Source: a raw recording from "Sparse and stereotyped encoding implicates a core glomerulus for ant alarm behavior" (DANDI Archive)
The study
The authors image odour-evoked calcium across the glomeruli of the antennal lobe, the brain's first smell centre, in living ants given alarm pheromones, general odorants or paraffin oil (negative control). They ask how alarm pheromones are represented and how alike this is between individuals.

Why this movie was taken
It is one trial of many in the unilateral alarm pheromone set, not chosen for what it shows. A transgenic worker, 92-99 days into adulthood, expresses GCaMP6s (brighter when calcium rises) in olfactory sensory neurons, whose axons end in the glomeruli. 48% 4-methyl-3-heptanol, an alarm pheromone, is given from 2.3 to 7.3 s. Right antennal lobe; up is lateral, right is anterior, though the picture may be rotated or mirrored. 40 volumes, about 1.2 s apart, 0-47.18 s; 0.385 µm per pixel. Each frame is a maximum projection of 8 planes (35-140 µm deep, 15 µm apart), so depth is lost. Left: fluorescence, dim planes brightened. Right: largest dF/F among planes against the first two volumes, black 0% or less, white +150%; falls are not shown. Sideways shifts were corrected; tissue movement or depth drift can still cause speckle, patches or bright edges. Bleaching is uncorrected.

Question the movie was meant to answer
Does fluorescence in the antennal lobe change around the odour, and if so where, when and for how long?

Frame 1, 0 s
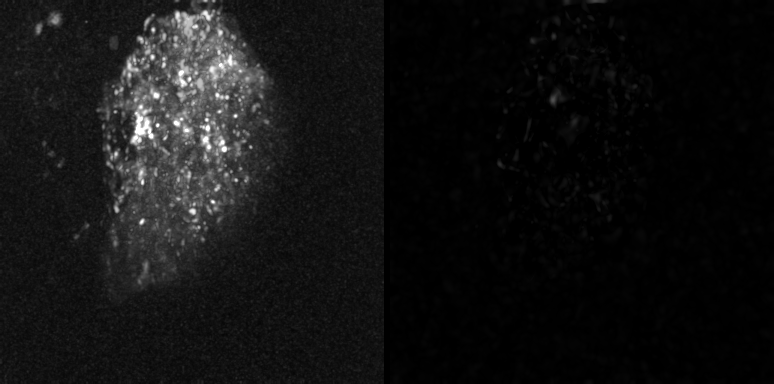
The right antennal lobe is at rest, before odour, with its sensory axons carrying baseline calcium. Olfactory sensory neurons in the antenna send these axons into the brain, where, as known from other insects, those sharing an odorant receptor converge on the same glomerulus and synapse onto projection neurons and local interneurons. Clonal raider ants have roughly 500 glomeruli, and each odour normally recruits only a subset. Receptor binding depolarises the neuron, spikes reach the terminals, and calcium enters to trigger transmitter release. GCaMP6s sits in the sensory neurons, so it reports this input, not the output of their unlabelled partners, and it decays slowly enough to outlast brief firing.

From 2.3 s, 4-methyl-3-heptanol will test which glomeruli the alarm pheromone recruits, and for how long.

Now the lobe fills with uneven resting fluorescence: diffuse neuropil crowded with bright puncta, clustered most densely near one edge. The puncta could be axon swellings or bundles, or autofluorescent granules; brightness alone does not show activity. Individual glomeruli are hard to separate because eight depths overlap. The dF/F map is almost empty, as expected since this volume helps set the baseline; its few faint patches probably reflect fluctuation or slight movement, and cannot be an odour response.

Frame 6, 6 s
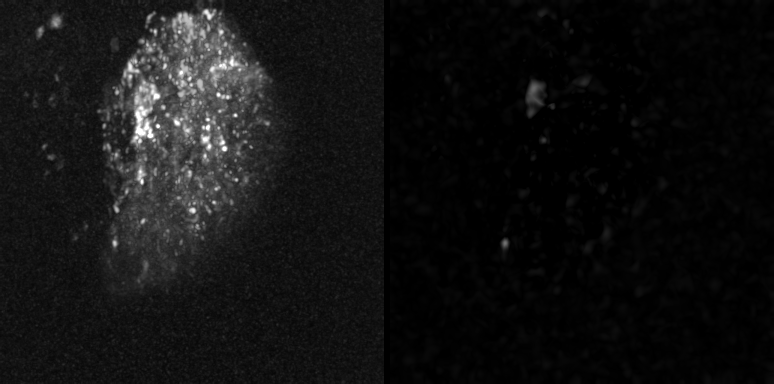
Sensory axons in one restricted part of the lobe have begun responding while 4-methyl-3-heptanol is on. Beside the dense cluster of puncta, a compact patch of neuropil brightens at 6 s and its internal texture fills in, with dF/F clearly positive but below the top of the scale. Its smooth, bounded shape, in neuropil that otherwise holds its position, suggests calcium entering the terminals of one glomerulus, or a few overlapping in depth, rather than tissue movement. Most of the lobe stays near baseline, as expected if few receptor types bind this pheromone.

The patch was not evident through 5 s, so the rise came more than two seconds after nominal onset. Odour travel to the antenna probably explains much of this, since transduction and GCaMP6s are faster.

A tiny spot at the lobe's far edge, faint at 5 s, is also brighter; it could be an axon or a shifting granule. A weak patch beside the main one remains uncertain.

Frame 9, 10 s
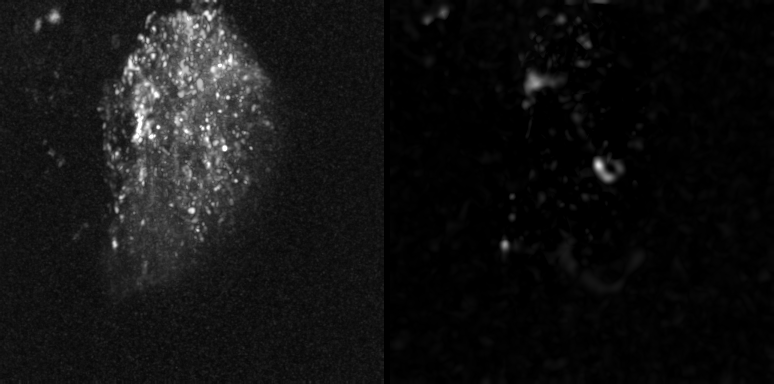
A second group of sensory axon terminals appears to join the response after the nominal odour end at 7.3 s. On the side of the lobe away from the dense puncta, a small crescent of dF/F appears at 8 s and by 10 s is brighter and almost a ring. This outline would fit calcium rising in the outer shell of one glomerulus, where sensory axons end in many insects, around a less responsive core. Its lateness may reflect lingering odour, a higher threshold or an offset response; one trial cannot separate these.

The first patch holds through 7 and 8 s, so its terminals stay loaded with calcium past the pulse. At 10 s it loses its lower part and spreads sideways, but speckle, a faint arc beyond the ring and brightening of granules outside the lobe appear together, suggesting the tissue moved. I would therefore not read that reshaping as recruitment. The ring began before this disturbance, though movement may exaggerate its later growth. The tiny edge spot persists, making flicker unlikely.

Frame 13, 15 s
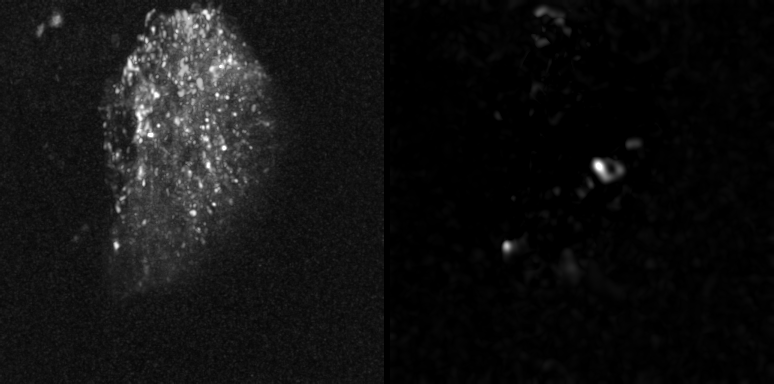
The second group of sensory terminals now carries the lasting signal. Its ring, about 9 µm across, brightens from 10 to 11 s, with one corner reaching the top of the scale, then keeps its shape and nearly all its strength through 15 s, more than seven seconds after nominal odour end. GCaMP6s decay alone should produce a decline, so this plateau suggests continued calcium entry, probably from lingering pheromone or prolonged firing. The ring outlasts the speckle, and a repeat of this odour in the same ant gave a ring of the same form at the same site, starting at about the same time. 6-methyl-5-hepten-2-one gave no comparable ring there, so displacement is an unlikely cause.

A small neighbouring patch, clear from 11 s, persists with it. A faint, smooth patch toward the lobe's far end, only 10-20% above baseline from 10 s, may be a further responding glomerulus, since the repeat showed one at the same site.

The first patch remains at 11 and 12 s, then almost vanishes by 13 s as the speckle subsides. That abrupt, shared loss suggests its 10-12 s form was partly movement, so its offset cannot be timed.

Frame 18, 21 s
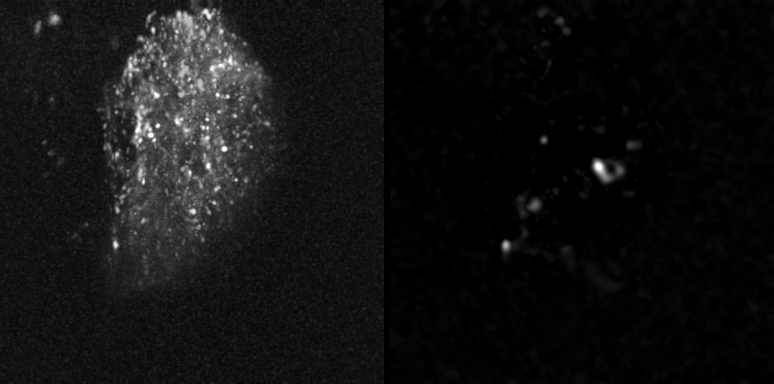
The ring of presumed sensory terminals passes its peak and begins to recover. Averaged over the ring, dF/F rises to about 100% near 17 s, then slips to about 75% by 21 s, almost 14 s after nominal odour end, while its outline and dark core stay the same. The brightest corner still sits at the top of the scale, which hides this early fall there. GCaMP6s in terminals that had stopped firing should have dimmed well before 17 s, so these axons probably kept admitting calcium, perhaps because pheromone lingered on the antenna or its receptors, and that entry is now waning. A change in depth could still add to the shape, but the ring's steady course while small signals elsewhere come and go favours a real calcium response.

Two small signals join late: a round spot from 16 s and a softer patch from 17 s nearer the persistent edge spot. Both last to 21 s, so they are not flicker, but their size and delay suit shifting puncta or spontaneous activity better than new odour recruitment. The first patch does not visibly return, and most sensory input stays near or below baseline.

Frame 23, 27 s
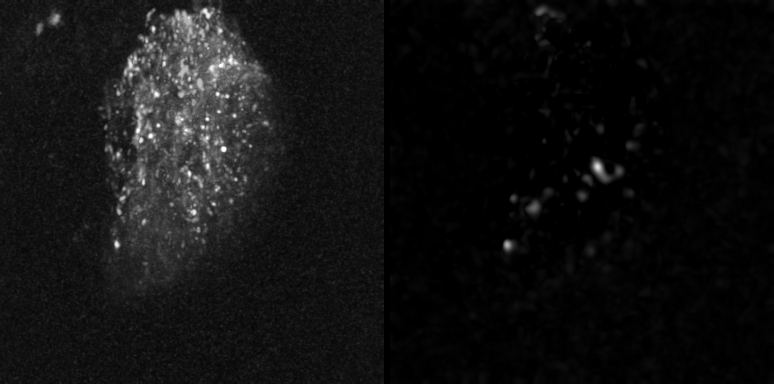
The ring of presumed sensory terminals keeps losing calcium signal, slowly and steadily. Its average falls from about 70% at 22 s to about 50% by 27 s, almost 20 s after nominal odour end, and its corner only now drops below the top of the scale. The ring is still nearly closed at 22 s, then opens from 23 s between its brightest corner and the opposite arm, leaving a hook by 25-27 s. The dimmest stretch of the rim reaches baseline first, which much of this opening needs; unequal clearance among overlapping terminals, or slight drift in depth, could sharpen it.

Tissue movement is also present. Irregular bright bodies dim at 23 s and return at 24 s, as if briefly out of plane, but the ring's strength barely changes between those two volumes, so that displacement does not explain its slow decline. Several small spots emerge around the hook by 25-27 s and are poor candidates for late odour recruitment. The round spot fades, while the edge spot and its neighbouring soft patch persist. The first patch stays silent, with no sign of renewed input there.

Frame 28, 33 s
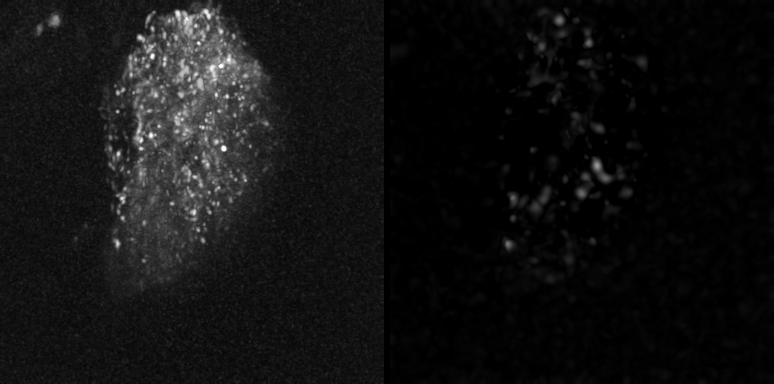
The hook-shaped remnant of the ring goes on recovering slowly, while the lobe probably shifts in depth again by 33 s, with no convincing new sensory recruitment. Small patches of dF/F appear together across the dense puncta, around the hook and toward the lobe's far edge. A shared change within about one volume, almost 26 s after nominal odour end, fits living brain tissue being displaced, perhaps by muscle or haemolymph movement, better than many receptor types firing together, although spontaneous activity could contribute. A faint arc outside the brightest neuropil that comes and goes between 28 and 31 s also favours movement.

The hook keeps its position, but its brightest corner falls from about 130% at 27 s to about 90% at 33 s, while the arm leading away from it changes little apart from its fading tip. Slow calcium clearance could do this, since overall bleaching is too weak to; depth drift could account for the uneven loss. A diffuse patch between the hook and the dense puncta varies from 29 s, too weakly and unevenly to count as renewed odour input. The edge spot persists, but is dimmer at 33 s.

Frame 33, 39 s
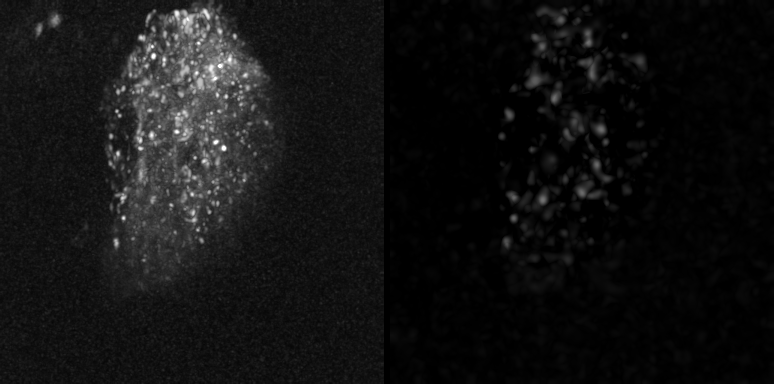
The lobe's tissue probably shifts in depth again, while its sensory axons show no convincing new odour input more than 30 s after nominal odour end. The small dF/F patches thin out by 35 s, return at 36 s and multiply across most of the lobe by 39 s, as puncta rearrange and the resting neuropil's far flank becomes more visible. Displacement of puncta and glomerular borders explains this better than many receptor types firing together, though spontaneous activity could add to it. A faint outer arc, present at 34 and 36 s but not 35 s, also fits movement.

The hook keeps its bright corner near 85-90% through 38 s, then drops to about 60% at 39 s as the speckle peaks. GCaMP6s clearance should be smoother, so this one step probably includes movement, but it falls on top of a decline already running for some 20 s and does not by itself argue against sustained calcium entry before it. A smooth, round patch between the hook and the lobe's opposite flank strengthens at 38-39 s; its glomerulus-like shape allows spontaneous input, but its timing follows the disturbance.

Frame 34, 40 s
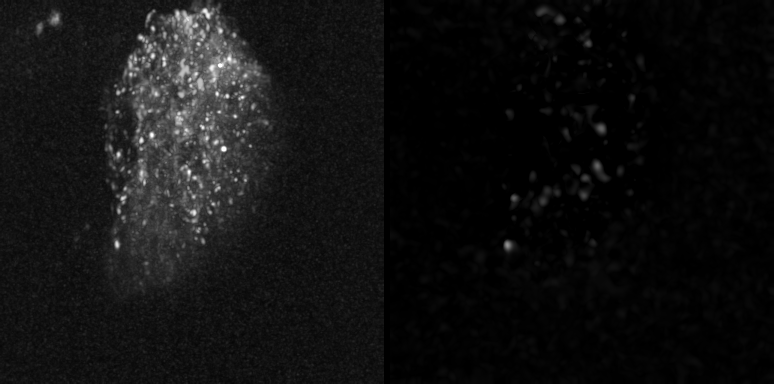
The lobe's tissue probably moves back toward its earlier depth, with no sign of fresh sensory input. Most of the scattered dF/F patches at 39 s fade together by 40 s, across regions that should receive axons from many receptor types. Such a shared drop within one volume fits a brief displacement partly reversing better than many sets of terminals clearing calcium in step.

The smooth round patch that I had left open as possible spontaneous input disappears with the speckle, so movement now looks the likelier cause, though a short calcium event cannot be excluded.

What remains is sparse. The short curved segment at the hook's position holds about 60% as the speckle clears, neither vanishing with it nor rebounding, so it is probably the fading end of the ring's calcium signal. A compact spot toward the dense puncta also stays. The edge spot behaves differently: it nearly doubles in dF/F over its bright punctum as the tissue returns, as a small structure moving through focus would. The return is probably incomplete, since the diffuse neuropil at the far end stays visible.

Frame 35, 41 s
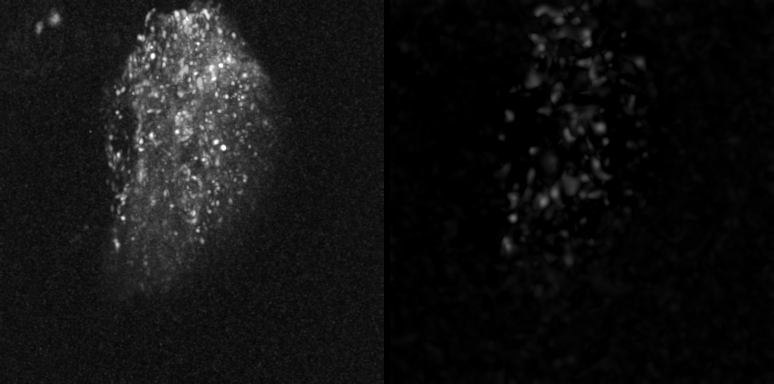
The lobe's tissue probably shifts in depth yet again, almost 34 s after nominal odour end, with no convincing new sensory input. Within one volume, small dF/F patches return across most of the lobe, from the dense puncta to the far edge, while puncta and irregular bright bodies in the resting neuropil rearrange. The return toward an earlier depth I inferred at 40 s was therefore brief at best. Such back-and-forth change fits repeated displacement, perhaps from muscle contraction or haemolymph pulses sampled only every 1.2 s; GCaMP6s in many sets of terminals should not rise and clear so abruptly together.

Smooth, dim patches also appear between the hook's position and the opposite flank, near the patch lost at 40 s. Their return with the speckle strengthens the movement reading, though spontaneous calcium in a glomerulus remains possible. The short curved segment and compact spot stay in place, little changed or slightly dimmer, so they show no renewed firing, while the edge spot fades.

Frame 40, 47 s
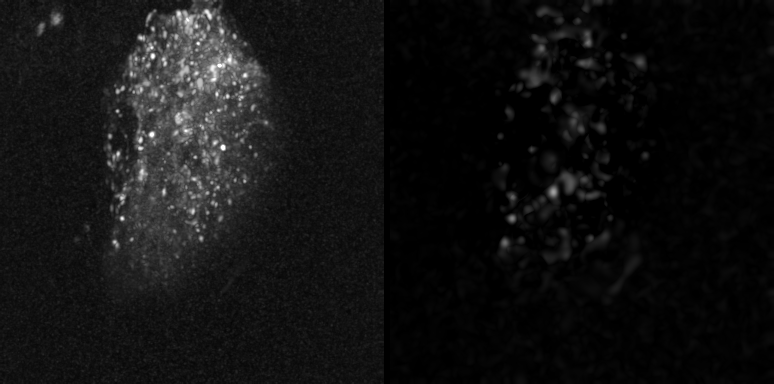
The lobe's tissue probably rocks between depths until the recording ends, with no convincing new odour input. The dF/F patches thin together at 42 s, return at 44 s, thin again at 45 s, then spread through 46 and 47 s. Sensory terminals with many different receptors should not load and clear calcium in such step, whereas haemolymph pumping or muscle contraction could move them all. Sampling every 1.2 s may disguise a faster rhythm.

The smooth round patch vanishes and returns with the speckle, so spontaneous firing there now looks less likely. Faint curved bands beyond the bright neuropil at 42, 46 and 47 s also suggest displaced tissue. A curved segment with a bright end survives every swing from 42 s, but it lies about 17 µm from the ring's site; this late start suits a lasting depth offset or spontaneous calcium, not odour. The ring's own remnant falls from about 47% at 42 s to 30%, no brighter than the speckle, so those terminals have nearly recovered.

The first patch and the ring are both good candidates for odour-evoked input: each arose before widespread speckle, and the ring recurs at the same site when this ant is given the odour again. Paraffin oil trials are still needed to assign them firmly.

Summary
In the clonal raider ant's antennal lobe, olfactory sensory axons release transmitter in glomeruli when receptor binding drives spikes and calcium entry; GCaMP6s reports that input. At 0 s the lobe shows only resting neuropil and bright puncta. By 6 s, during 4-methyl-3-heptanol (2.3-7.3 s), one compact patch beside the dense puncta brightens, probably one or a few glomeruli loading calcium. It holds through 8 s, then is confounded by tissue movement and is nearly gone by 13 s.

A second signal starts as a crescent at 8 s, becomes a ring by 10 s and peaks near 17 s. It then fades smoothly, to about a third of its peak over 15 s, opening into a hook by 27 s; a short remnant is left at 40 s and almost nothing above the speckle at 47 s. A fainter smooth patch toward the lobe's far end rises 10-20% from 10 s. From about 33 s, patches across the lobe come and go together, probably because the tissue rocks in depth.

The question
Yes, in a very restricted part of the lobe. The first patch is absent through 5 s, clear at 6 s and held to 8 s; its end cannot be timed. The ring starts at 8 s, outlasts the odour by tens of seconds and is nearly recovered by 47 s. Displacement probably adds to its step down at 39 s, but is unlikely to be its cause: a repeat of this odour in the same ant gave the same ring at the same site and about the same time, and another ant given the same dose showed a patch beside its dense puncta, then a compact, slowly fading signal starting at 8 s. With 6-methyl-5-hepten-2-one, this ant's first-patch site responded strongly but no comparable ring appeared, so the two inputs probably differ in tuning. The scattered patches at 47 s should not count as a response. Paraffin oil trials are still needed for a firm assignment. Sparse input fits other work, in which a few of about 500 glomeruli respond to alarm pheromone (PMC11265976).

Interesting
1. The ring has a dark core at 15 s, and had one in the repeat trial. Sensory terminals may load calcium mainly in a glomerulus's outer shell, or several small terminals may surround an unresponsive gap. Confidence in a shell is moderate. Fast single-plane imaging with a calcium-insensitive red reporter in the same axons, plus synaptic staining, would separate these.

2. The edge spot rises during the odour, from 5 to 7 s, over a bright punctum that is inconspicuous at 0 s but clear at 15, 27 and 40 s. It may be a granule carried into plane, or an axon swelling with lasting calcium. Late in the recording it dims whenever the speckle returns, so it depends on depth and I favour the granule, moderately. Spectral imaging could identify autofluorescence such as age-related lipofuscin, and unlabelled ants of the same age would be a control.

3. Late patches fluctuate together across the lobe. Haemolymph pumping or muscle contraction could move the brain, perhaps more strongly after alarm odour. I am fairly confident of movement, but not of its cause or any odour link. Faster volumes with simultaneous heart and muscle recording, compared with paraffin oil, would test this.

